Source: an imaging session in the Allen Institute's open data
# A late wave in visual cortex that depends on running

In this mouse, what primary visual cortex did with a picture depended on what her legs were doing. When she stood still, a flashed photograph produced two brief bursts, one as it appeared and one as it vanished, with a trough between them. When she ran, the trough filled with a slow wave of activity. The slowest cells in that wave, nearly a quarter of all those recorded, gave only a seventh of their running response when she was still. The fast bursts and the slow wave were concentrated at different depths.

The mouse was also only partway to mastering her task. Her cortex signalled changes to all eight pictures, yet she answered mainly to three. And when she did earn water, cells in two of the deeper planes fell to little more than half their usual activity.

## The tissue and the task

Primary visual cortex receives the eye's signals through the thalamus. In the textbook circuit these arrive mainly in layer 4, pass up to layers 2 and 3, and leave through layer 5, while local inhibitory neurons limit how strongly and how long the other cells fire.

This five-month-old female made a fast calcium indicator, jGCaMP8s, in neurons of all classes, and the indicator was anchored in their cell bodies. Most of the cells are presumably excitatory, with unidentified inhibitory cells among them. A two-photon microscope followed 3,278 neurons for 75 minutes in eight stacked planes, each 400 µm wide, at nominal depths of 58 to 281 µm. Below, "brightness" means fluorescence relative to a cell's baseline, and "activity" means firing estimated from it.

The mouse, head-fixed on a running disc, was at the training stage in which natural photographs replace striped patterns. One of eight pictures flashed for 250 ms, followed by 500 ms of grey, over and over for an hour. She earned water by licking 150 to 750 ms after a change of picture. Five minutes of plain grey came before and after the task, and a film closed the session.

For 43 minutes she worked, running almost constantly at about 41 cm/s and catching 72 of 214 changes. Her speed swung by 9 cm/s with every flash, and she began slowing before each picture appeared. Then she largely quit. In the last 17 minutes she caught 3 of 89 changes and alternated between running and standing, which allows the two states to be compared under the same stimulus.

As usual in this area, the cells were selective. Some 63% were excited by at least one repeated picture, typically by two of the eight, and 27% were suppressed by at least one. The top three planes were the least responsive, with 39% excited and 9% suppressed, against 80% and 43% in the bottom three.

## Fast and slow responses alternate with depth

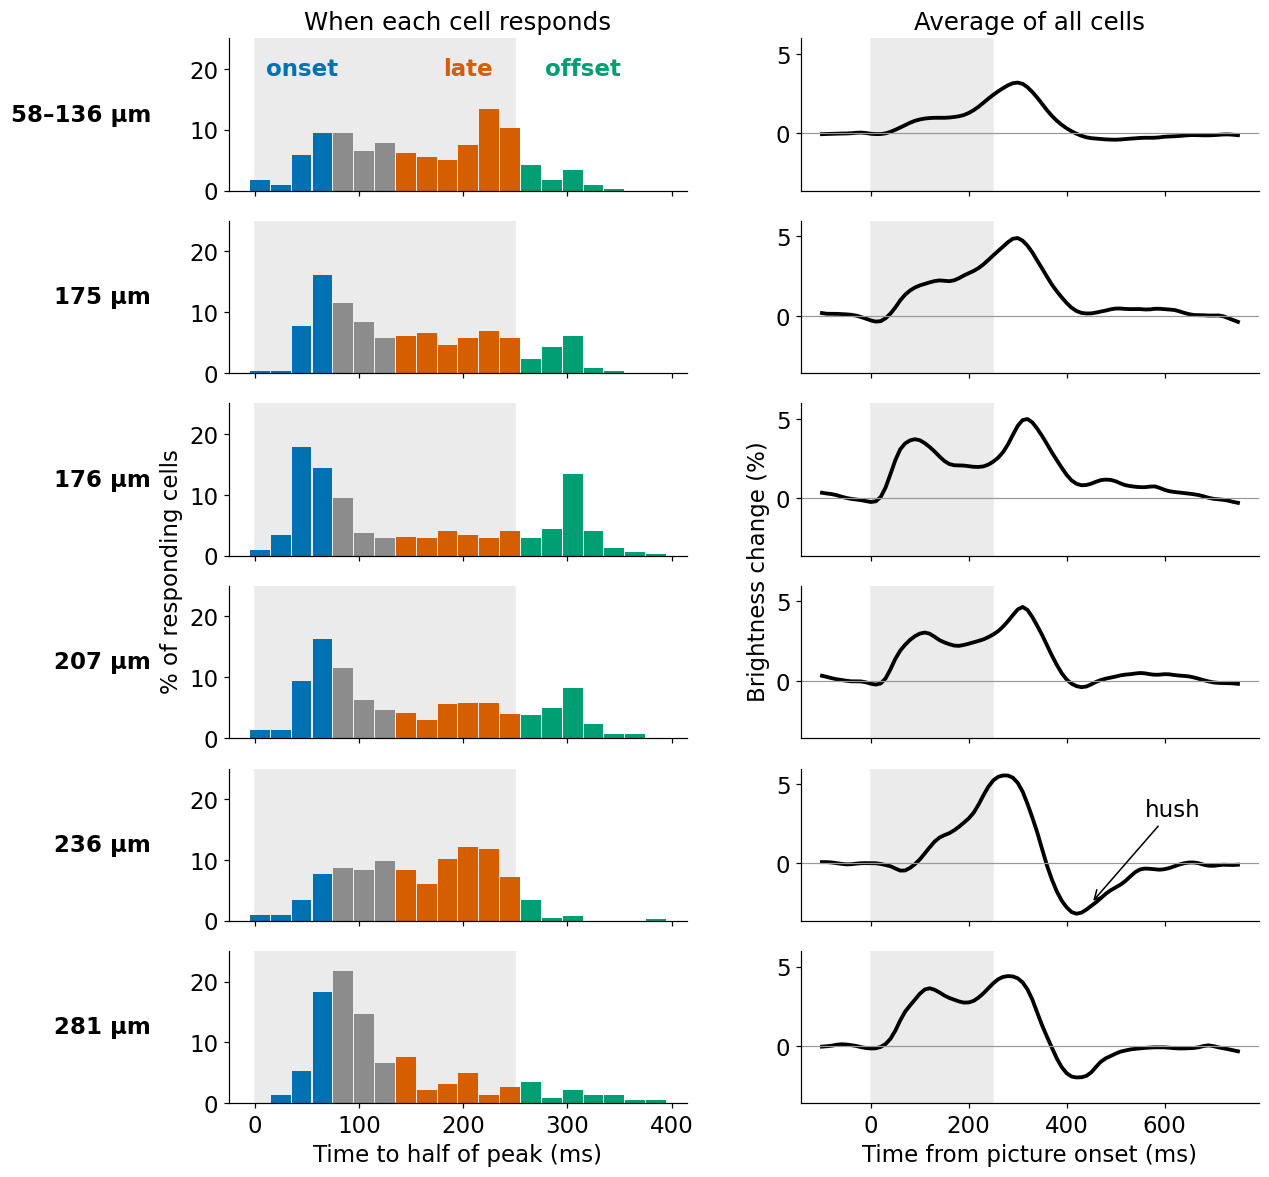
The figure shows when cells responded to their best picture (left) and the average of all cells (right), with the picture's duration shaded. Among the 2,025 cells with large responses, timing for that picture was highly repeatable, correlating at 0.90 between separate sets of trials. Three kinds of response stood out from a continuous spread. Onset cells reached half their peak within about 70 ms. Late cells took 150 to 260 ms, so they were rising while the picture was still present. Offset cells waited until it had gone and rose about 50 ms afterwards. These are not fixed cell types: timing for a cell's best and second-best pictures correlated at only about 0.3.

The plane at 176 µm was dominated by the picture's beginning and end: 37% of its responding cells were onset cells and 26% were offset cells. The planes on either side, at 175 and 207 µm, were more mixed. Above this fast band, in the top three planes, late cells made up 48% of responders. Just below it, at 236 µm, they made up 52%, and offset cells almost vanished, at 3%. At 281 µm the tissue turned fast again, with two-thirds of responders reaching half their peak by 120 ms. Cell bodies there were also larger, about 12.5 µm across against 10 to 11 µm in the planes just above.

Offset responses were not the tail of an earlier response. Only 2% of offset cells had been excited by the arrival of the picture whose removal drove them, and 22% had been measurably suppressed by it. Yet 58% were excited by the arrival of a different picture, much like other responding cells. This would fit a receptive field with light-preferring and dark-preferring regions, for which removing a pattern of the wrong contrast resembles presenting the right one.

The fast band may lie in layer 4, and the large fast cells in layer 5, since thalamic axons are known to reach both. That assignment is a guess, because those layers normally lie deeper than the depths logged here, and the slow plane at 236 µm had the same small, crowded cells as the fast band. The depths are evidently approximate: the planes labelled 175 and 176 µm were aimed 40 µm apart and contained different cells.

## Running lets the late cells respond

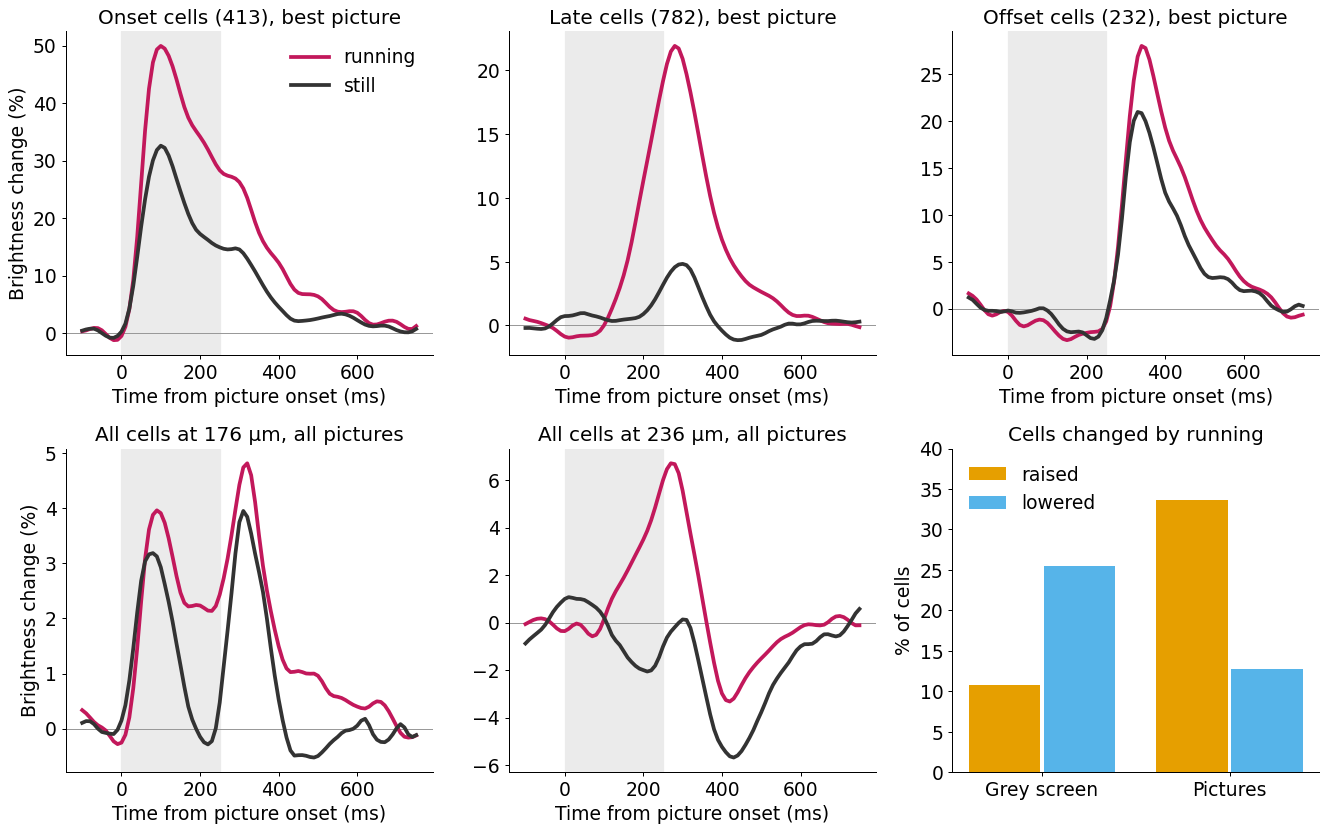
The traces compare 481 flashes during running with 270 during stillness, interleaved through the last 17 minutes. The cells were classed by their timing earlier in the session. In the still mouse, onset cells kept 63% of their running response and offset cells kept 77%. The 782 late cells kept 14% (95% interval, 9 to 21%). Their best picture brightened them by 21% during running, while at rest only a bump of under 5% remained, near the time of the offset burst. The dependence was graded, since the roughly 600 cells with timing between onset and late kept about 40%.

Running therefore changed the shape of the whole population's response. It raised activity 1.35-fold in the first tenth of a second and 2.1-fold in the last tenth of the picture. In the grey interval just before the next flash it made no difference. At 176 µm the two fast bursts were nearly the same in both states. At 236 µm the average response reversed, so that a picture which excited the plane during running dimmed it at rest.

Closed eyes cannot explain the loss, because the fast responses survived. Blur from neighbouring tissue or a shaking brain is also unlikely, because the wave was much larger for each cell's own picture and appeared in large, discrete calcium transients too. Nor did the wave depend on the mouse's habit of slowing for each flash. It kept at least four-fifths of its size after she quit, when that rhythm had shrunk to a third or less.

Electrical recordings have shown that locomotion shifts neurons in this area from transient to sustained responses (Horrocks and colleagues, 2024, PMC11289260). This session suggests that much of the sustained part is carried by different cells from those giving the first burst. Late and intermediate cells each supplied just over a third of what running added around the picture's end, and onset cells only an eighth. A plausible mechanism is that the first burst recruits inhibition, which at rest cuts off further spread. Running would weaken that inhibition or strengthen excitation between cortical cells, letting slower cells climb to threshold. Arousal and a wider pupil accompany running and could be the real cause.

Without pictures, running had the opposite net effect. On plain grey it lowered 26% of cells and raised 11%, where chance would give about 1% in all. Total activity fell by 25% in the grey period before the task and by 13% in the one after. With pictures, running raised 34% of cells and lowered 13%, and total activity rose by 30%.

The cells changed sides almost entirely in one direction. Of 355 cells that running excited on grey, 298 were also excited during pictures and just 4 reversed. Of 836 that it suppressed on grey, only 207 stayed suppressed and 108 became excited. A minority thus follows locomotion in either setting, while for many others running lowers background firing and favours visual drive. The fall on grey is unexpected. In other work, running raised activity on grey and striped screens alike, and its effect differed mainly in darkness (Pakan and colleagues, 2016, PMC5030095). One guess is that running here raised both visual gain and a steady background inhibition, of which only the second shows on a blank screen.

## After each picture, a hush and then a climb

Between about 120 and 210 ms after each picture ended, the column went quiet. Activity fell to 59% of its level later in the same grey interval. At 236 µm it fell to 45%, with nine cells in ten taking part, and the dip followed all eight pictures. It shows in the first figure as a drop below baseline in the two deepest planes.

Fatigue in cells that had just fired is not a sufficient explanation. The 1,160 cells that no repeated picture measurably excited were hushed just as much, to 55%. New calcium transients arising from a quiet baseline also became rarer, both at 236 µm and in the top planes, although not in the fast planes at 176 and 281 µm.

A plausible cause is a pulse of shared inhibition, recruited by the offset burst, together with the loss of visual drive. In the still mouse, each of the two bursts was followed by a trough. Running filled the first trough but left much of the second. Because every picture lasted the same time, the session cannot prove that the hush is timed from the picture's end.

Out of the hush, 246 cells (7.5%) climbed steadily until the next picture knocked them down again. They made up 10 to 13% of the three deepest planes and 3 to 6% of the top four. Such ramps look like anticipation, and they are known in one inhibitory class, the VIP cells, in this task (Garrett and colleagues, 2020, PMC7043888).

Here a simpler reading fits most of the evidence. These cells rose from 6% to 20% above baseline during each gap, and during minutes of plain grey, with no flash due, they sat at 18%. They also ramped about three-quarters as much when the mouse had quit and was standing still. They seem to be cells that are active on a blank screen and recover after every interruption.

One observation suggests more than recovery. When the flashes ended for good, these cells kept climbing, and averaged 42% above baseline between 1 and 2.5 seconds after the last one. That was their highest sustained level of the session. It could be a rebound from an hour of suppression or a response to the missing flash. But it happened only once, just after the mouse had started to run.

## The cortex reports more changes than the mouse does

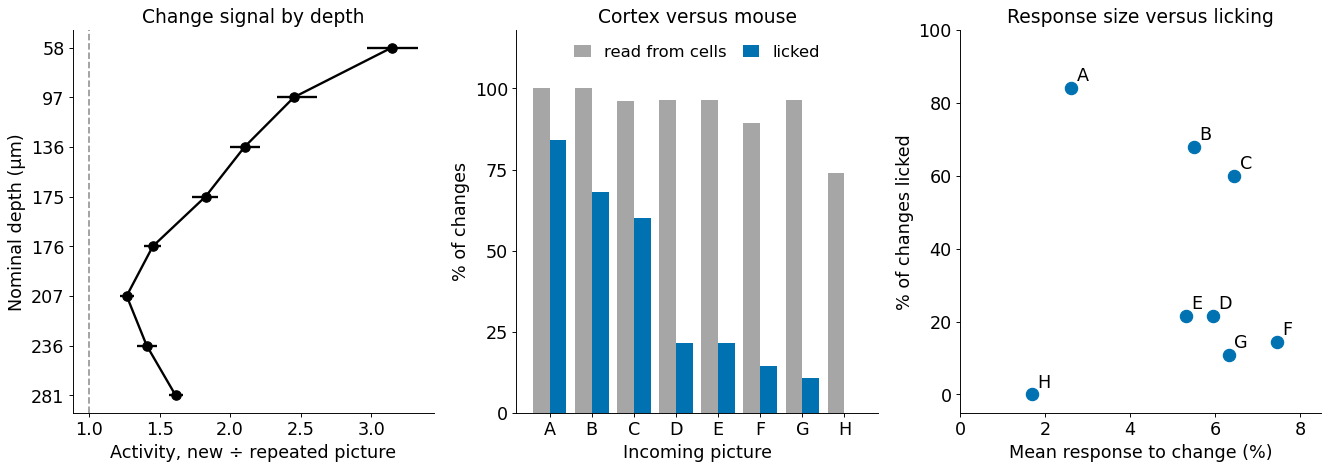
A new picture evoked more activity than the same picture repeated, and the size of that advantage depended on depth (left). In the first 200 ms it was 1.3-fold at 207 µm and 1.5-fold at 176 µm. It grew steadily towards the surface, to 2.1-fold at 136 µm, 2.5-fold at 97 µm and 3.2-fold in the sparse top plane. It also grew slightly with depth, to 1.6-fold at 281 µm. The advantage was gone by the second flash.

These ratios include background firing, which was much higher in the deeper planes. Counting only the rise above background, a change doubled the response even at 176 and 207 µm, and multiplied it five- to sevenfold in the top three planes. The extra activity itself was no greater at the top than at the bottom. The upper cells stand out because repeated pictures drove them so little.

The change signal did not require the mouse to be working. During running, the overall ratio was 1.64 while she worked and 1.61 after she quit. Synapses that weaken with use have been proposed as the memory in this task (Hu and colleagues, 2021, PMC8480767). If each relay adds some weakening, and the fast band is indeed the input, the ratio should grow with distance from that band, as it did here.

The mouse used this signal unevenly (middle). While working, she caught 71% of changes to three pictures, here called A to C, and 14% of changes to the other five. She never caught a change to H in 27 chances. On about a quarter of her misses she did lick, but too late, and counting these raises the two rates to 88% and 28%. The preference held in both halves of the working period. She was not simply licking whenever a favourite was on the screen, since repeats of those three drew licks on only 2 to 4% of flashes.

The cells had the information she neglected. A weighted sum of their responses, tested on trials it had not been fitted to, detected 93% of changes while mistaking 6% of repeats. It detected 91% of the changes she missed. For pictures D to G it found 89 to 96% of changes, where she caught 11 to 21%. Held to her own rate of false alarms, about 2%, it still found 87% of all changes.

Response size did not explain her preferences either (right; correlation −0.11 across the eight pictures). Picture F drove this patch hardest and was caught 14% of the time. Picture A gave about a third of that response and was caught 84% of the time. The three favoured pictures did not evoke unusually similar patterns of activity. The top plane seemed to prefer them, but that came down to a handful of cells, most tuned to a single picture.

Two results do link cortex to choice. Picture H evoked the weakest response and was also the hardest change to read from the cells. And for a given picture, early activity in the upper five planes was about 15% greater on catches than on misses, a modest effect absent from the deeper planes. Still, the main limit on performance seems to lie outside this patch. One guess is that circuits downstream had so far linked only some pictures' change responses to licking. Another is that she relied on a part of the screen that these cells do not see.

## Earning water quiets the column

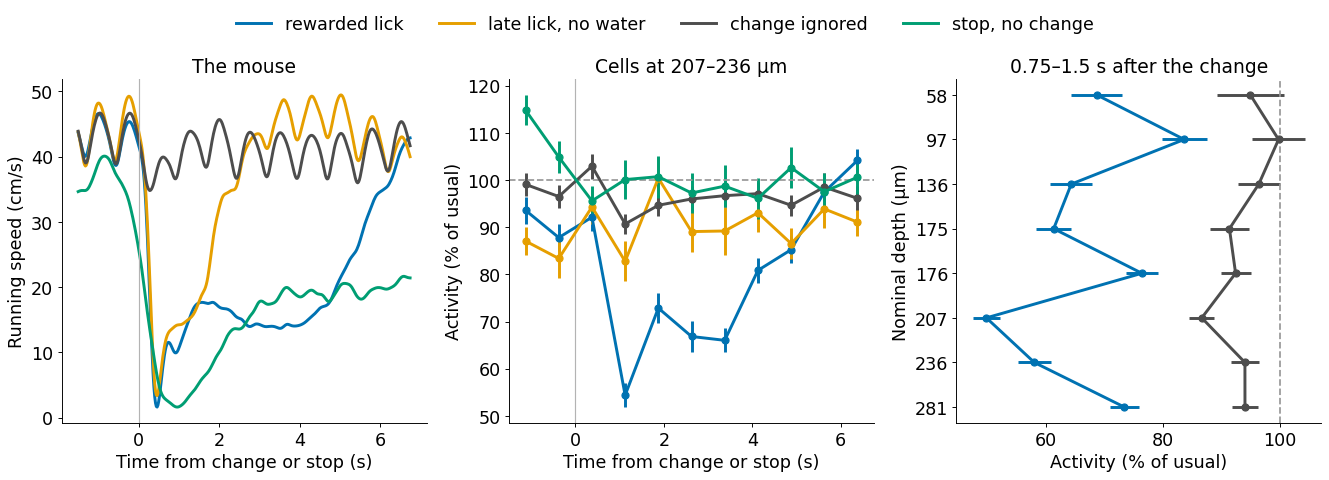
On a successful trial the mouse halved her speed within about 250 ms, nearly stopped, and licked at about 565 ms. During the next flash cycle, activity at 207 to 236 µm fell to 54% of its usual level for that picture during running, having been about 90% just before the change. It was below 80% on 66 of the 75 catches. It stayed low while she drank and recovered after five to six seconds.

Every plane was affected, and the population as a whole fell to 63%. In the two most affected planes, 55% of cells were significantly dimmer than after ignored changes and 14% were brighter, and onset cells lost as much as late cells. Large calcium transients became rarer by about the same proportion as activity, which argues against a small shift of focus as the cause.

Since running raises activity during pictures, stopping is the obvious explanation, and it may account for a part. The cells most helped by running tended to lose the most, and steady stillness left these planes at 80% of usual, against 111% during running in the same minutes. But spontaneous stops took them only from 115% to 99%. Ignored changes left them at 91%. Most telling were 34 trials on which she braked just as hard but licked too late for water. Activity then stood at 83%, about where it had been before the change.

The deep quiet therefore goes with collecting a reward, although water and sustained licking cannot be separated here. Six free drops given while she was working were all followed by a dip. After she quit, when she licked much less, a brief dip still followed all three rewards she earned but only two of seven free drops. A guess is that drinking briefly withdraws an arousal-related drive that keeps these cells active. Narrowing of the eyelids during drinking could also contribute, and no eye measurements were available.

## What the session suggests

These observations come from one column in one mouse on one day, and none of the mechanisms was tested directly. Together they suggest a graded division of labour. Cells at 176 µm mark the arrival and departure of a picture whether the animal runs or rests. Every depth responds more to a change, but the cells near the surface are the most selective for it. The cells at 207 to 236 µm are the most sensitive to what the animal is doing: they respond strongly during running and lose much of their activity while she drinks. At this stage of training, the column already carried a change signal far more reliable than the mouse's own answers.

